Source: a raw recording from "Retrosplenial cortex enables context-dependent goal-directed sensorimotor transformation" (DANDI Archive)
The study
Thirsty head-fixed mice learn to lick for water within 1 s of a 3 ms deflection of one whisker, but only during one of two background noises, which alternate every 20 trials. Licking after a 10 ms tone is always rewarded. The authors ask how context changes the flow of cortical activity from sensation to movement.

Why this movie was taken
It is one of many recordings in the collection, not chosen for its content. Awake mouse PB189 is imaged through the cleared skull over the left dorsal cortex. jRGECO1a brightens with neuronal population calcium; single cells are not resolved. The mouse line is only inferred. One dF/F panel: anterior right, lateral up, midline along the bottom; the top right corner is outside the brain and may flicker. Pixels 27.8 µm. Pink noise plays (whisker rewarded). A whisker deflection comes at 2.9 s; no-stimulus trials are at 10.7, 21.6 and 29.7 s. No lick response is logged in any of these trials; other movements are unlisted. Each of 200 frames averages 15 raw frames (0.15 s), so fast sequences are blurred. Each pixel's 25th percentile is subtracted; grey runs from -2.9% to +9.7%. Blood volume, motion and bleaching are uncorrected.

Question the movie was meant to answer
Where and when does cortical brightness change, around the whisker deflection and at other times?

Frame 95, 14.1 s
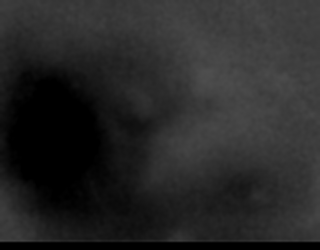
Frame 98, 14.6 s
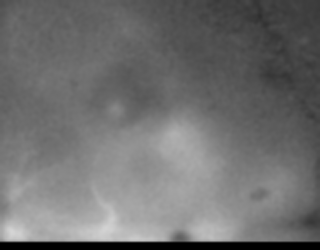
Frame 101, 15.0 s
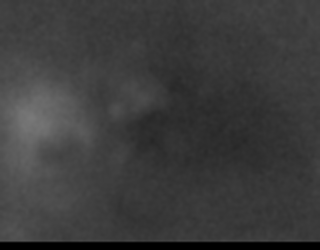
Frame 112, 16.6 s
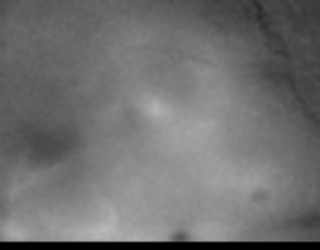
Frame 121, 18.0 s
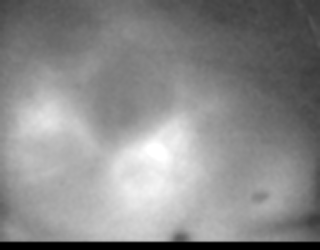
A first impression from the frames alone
Deep, sharply bordered visual lows flip within one 0.15 s step and may be aliased or real off-periods. Frames: visual cortex falls below the display floor at 14.1 s, is near baseline at 14.3 s, is low again at 14.4 s as a sharply edged wedge, rises by 14.6 s, and repeats such reversals at 15.5-16.2 s. Similar lows occur at 0.5, 1.7, 7.7, 22.5, 23.7 and 27.3 s, and the edge resembles an area border. Established: visual and retrosplenial cortex share bouts near 5 Hz in awake mice (PMC12894671). Inference: the notes' 5 Hz reading has a problem. Averaging over 0.15 s passes only about 30% of a 5 Hz sine and folds it to about 1.7 Hz, so visible swings of 3% or more would need swings near 10% at full rate. A slower rhythm or isolated network-wide off-periods may fit better. The result would decide whether these are oscillations or discrete silences.

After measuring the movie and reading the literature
Brief area-sized dark patches in awake mouse cortex
In an awake mouse, the visual area and sometimes its neighbours repeatedly dimmed and recovered within a fraction of a second, most simply as part of the irregular fast activity of quiet waking; whether these are a rhythm or true silences cannot be told from this clip.

What could not be tested comes first: no full-rate trace, pupil, whisker record, same-animal blood channel or visual-area map was available, and the rhythm tests that could be run were negative.

Seen. The left visual area darkens and recovers within one or two 0.15 s frames. Frames 94-99 read -1.6, -2.9 (floor), +0.2, -2.2, +2.6, +3.3%; frames 103-106 read +2.5, -2.5, -0.3, -2.4% (with frame 94 taken as the frame before the floor). There are 12 single-frame V1 dips of at least 1%. Retrosplenial cortex dips with them in 5 of 12, barrel in 4, jaw and motor cortex in 0. The patches are area-sized, but their edges are 0.5-1.3 mm wide, so the sharp border is not confirmed.

Could processing make them? Averaging 15 raw frames cannot create a local low; it blurs it, fixes its apparent duration at one frame and can fold faster rhythms. Subtracting the 25th percentile moves only the zero. Display clipping hides depth and sharpens edges. The clip was not chosen for content. The outside corner is flat during the lows, and tdTomato V1 changes are about a third as large with no dip of 1.5% or more; that is one clip of one other mouse. A neural origin is therefore inferred, strongly.

Repeats: dips of at least 1.5% occur in 3 of 5 calcium clips, from 2 of 3 mice. In the second PB189 clip 9 of 22 smaller dips fall in laser windows covering 20% of the time, so part of that repeat may be laser-related.

Rhythm or silence? Neither is shown. The dip count is what a correlated noise process of the same variance gives (12 against 13.7, p 0.74); no spectral peak stands out; the spacing in the faster movie is not beyond chance (p 0.07). V1 flips up as often as down, with skew -0.05, whereas modelled 100 ms silences give -1.1 and few peaks. A modelled 5 Hz rhythm gives similar counts, so aliasing is not excluded. Ten of 12 dips fall in dim periods, but the stillness link is negligible.

I read them as troughs of irregular quiet-waking cortical fluctuation (75%). That they are the published 3-6 Hz state is untested (45%). That state is already described by widefield calcium imaging (PMC7758730), and its V1 pauses last 50-150 ms (PMC6367010), so rhythm and off-period are not exclusive. The searched source paper does not discuss them. What is new is little: single-event pictures in varying area combinations.

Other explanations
1) Discrete, arrhythmic, area-bounded off-periods: about 12%. For: no spectral peak; area combinations vary, RSC 5 of 12 and barrel 4 of 12. Against: near-equal dips and peaks, skew near 0, forward model.
2) Sustained 5 Hz V1-RSC rhythm aliased to 1.7 Hz: about 5%. For: V1-RSC high-pass correlation 0.44; a 5 Hz model gives 15 dips and 15 peaks, skew 0, which resembles the counts. Against: no 1.7 Hz peak; V1-barrel correlation is the same (0.43); RSC dips in only 5 of 12.
3) Haemodynamics, motion or illumination as main cause: about 4%. Against: 5% steps in 0.15 s, flat corner, weak tdTomato change. For: the tdTomato clip does contain one V1 dip (frame 146), a broad vessel-marked darkening, and this is one clip of another mouse.
4) Stimulus or laser: about 1% in the main movie, which has no laser and only one deflection. In the PB189 laser movie 9 of 22 V1 dips fall in the laser windows, which are 20% of the time, so the laser may add some there; 13 of 22 are outside.
5) Interictal or other abnormal activity: about 3%, untested.

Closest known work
Nearest: PMC7758730 (opened), widefield GCaMP in task mice: global 3-6 Hz power, higher before Misses, mostly local spiking. Same: widefield calcium, task. Differs: power averages over trials, not single patch-like lows.
PMC6367010 (opened), V1 silicon probes: waking 3-6 Hz rhythm with 50-150 ms non-spiking periods similar to DOWN states. Same: area and time scale compatible. Differs: electrophysiology, a clear rhythm.
PMC12894671 (opened), voltage imaging: 5-Hz bouts in V1 shared with RSC. Same: area pair. Differs: a resolved rhythm; here RSC joins in 5 of 12.
PMC6510533 (opened): fast ongoing widefield voltage and calcium fluctuations across areas, 2-7 Hz. Differs: bilaterality.
PMC12632314 (abstract only): induced ON/OFF periods in awake mice.
PMC5444194, PMC8815448: could not be opened.
Left as new: only single-event pictures of such lows with jRGECO1a, in varying area combinations.

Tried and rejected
Spectral peak over AR(2): none in calcium movies; the same test finds a 2 Hz component in tdTomato V1 (p 0.004), perhaps aliased pulse or breathing, so it can detect one. Dip excess over AR(2): none (12 against 13.7). Regular 0.2-0.3 s spacing: p 0.07. One-sided silence by skew: no. V1-RSC specificity: no, barrel equal. Link to stillness: negligible (8 of 12, medians 0.063 and 0.064), although the lowest-decile V1 frames have less corner texture than bright frames (0.063 against 0.109), which mainly shows that bright frames move. Sharp border: no, 0.47-1.3 mm. Laser as sole cause in the second PB189 clip: no, 13 of 22 outside, but there is an excess inside.

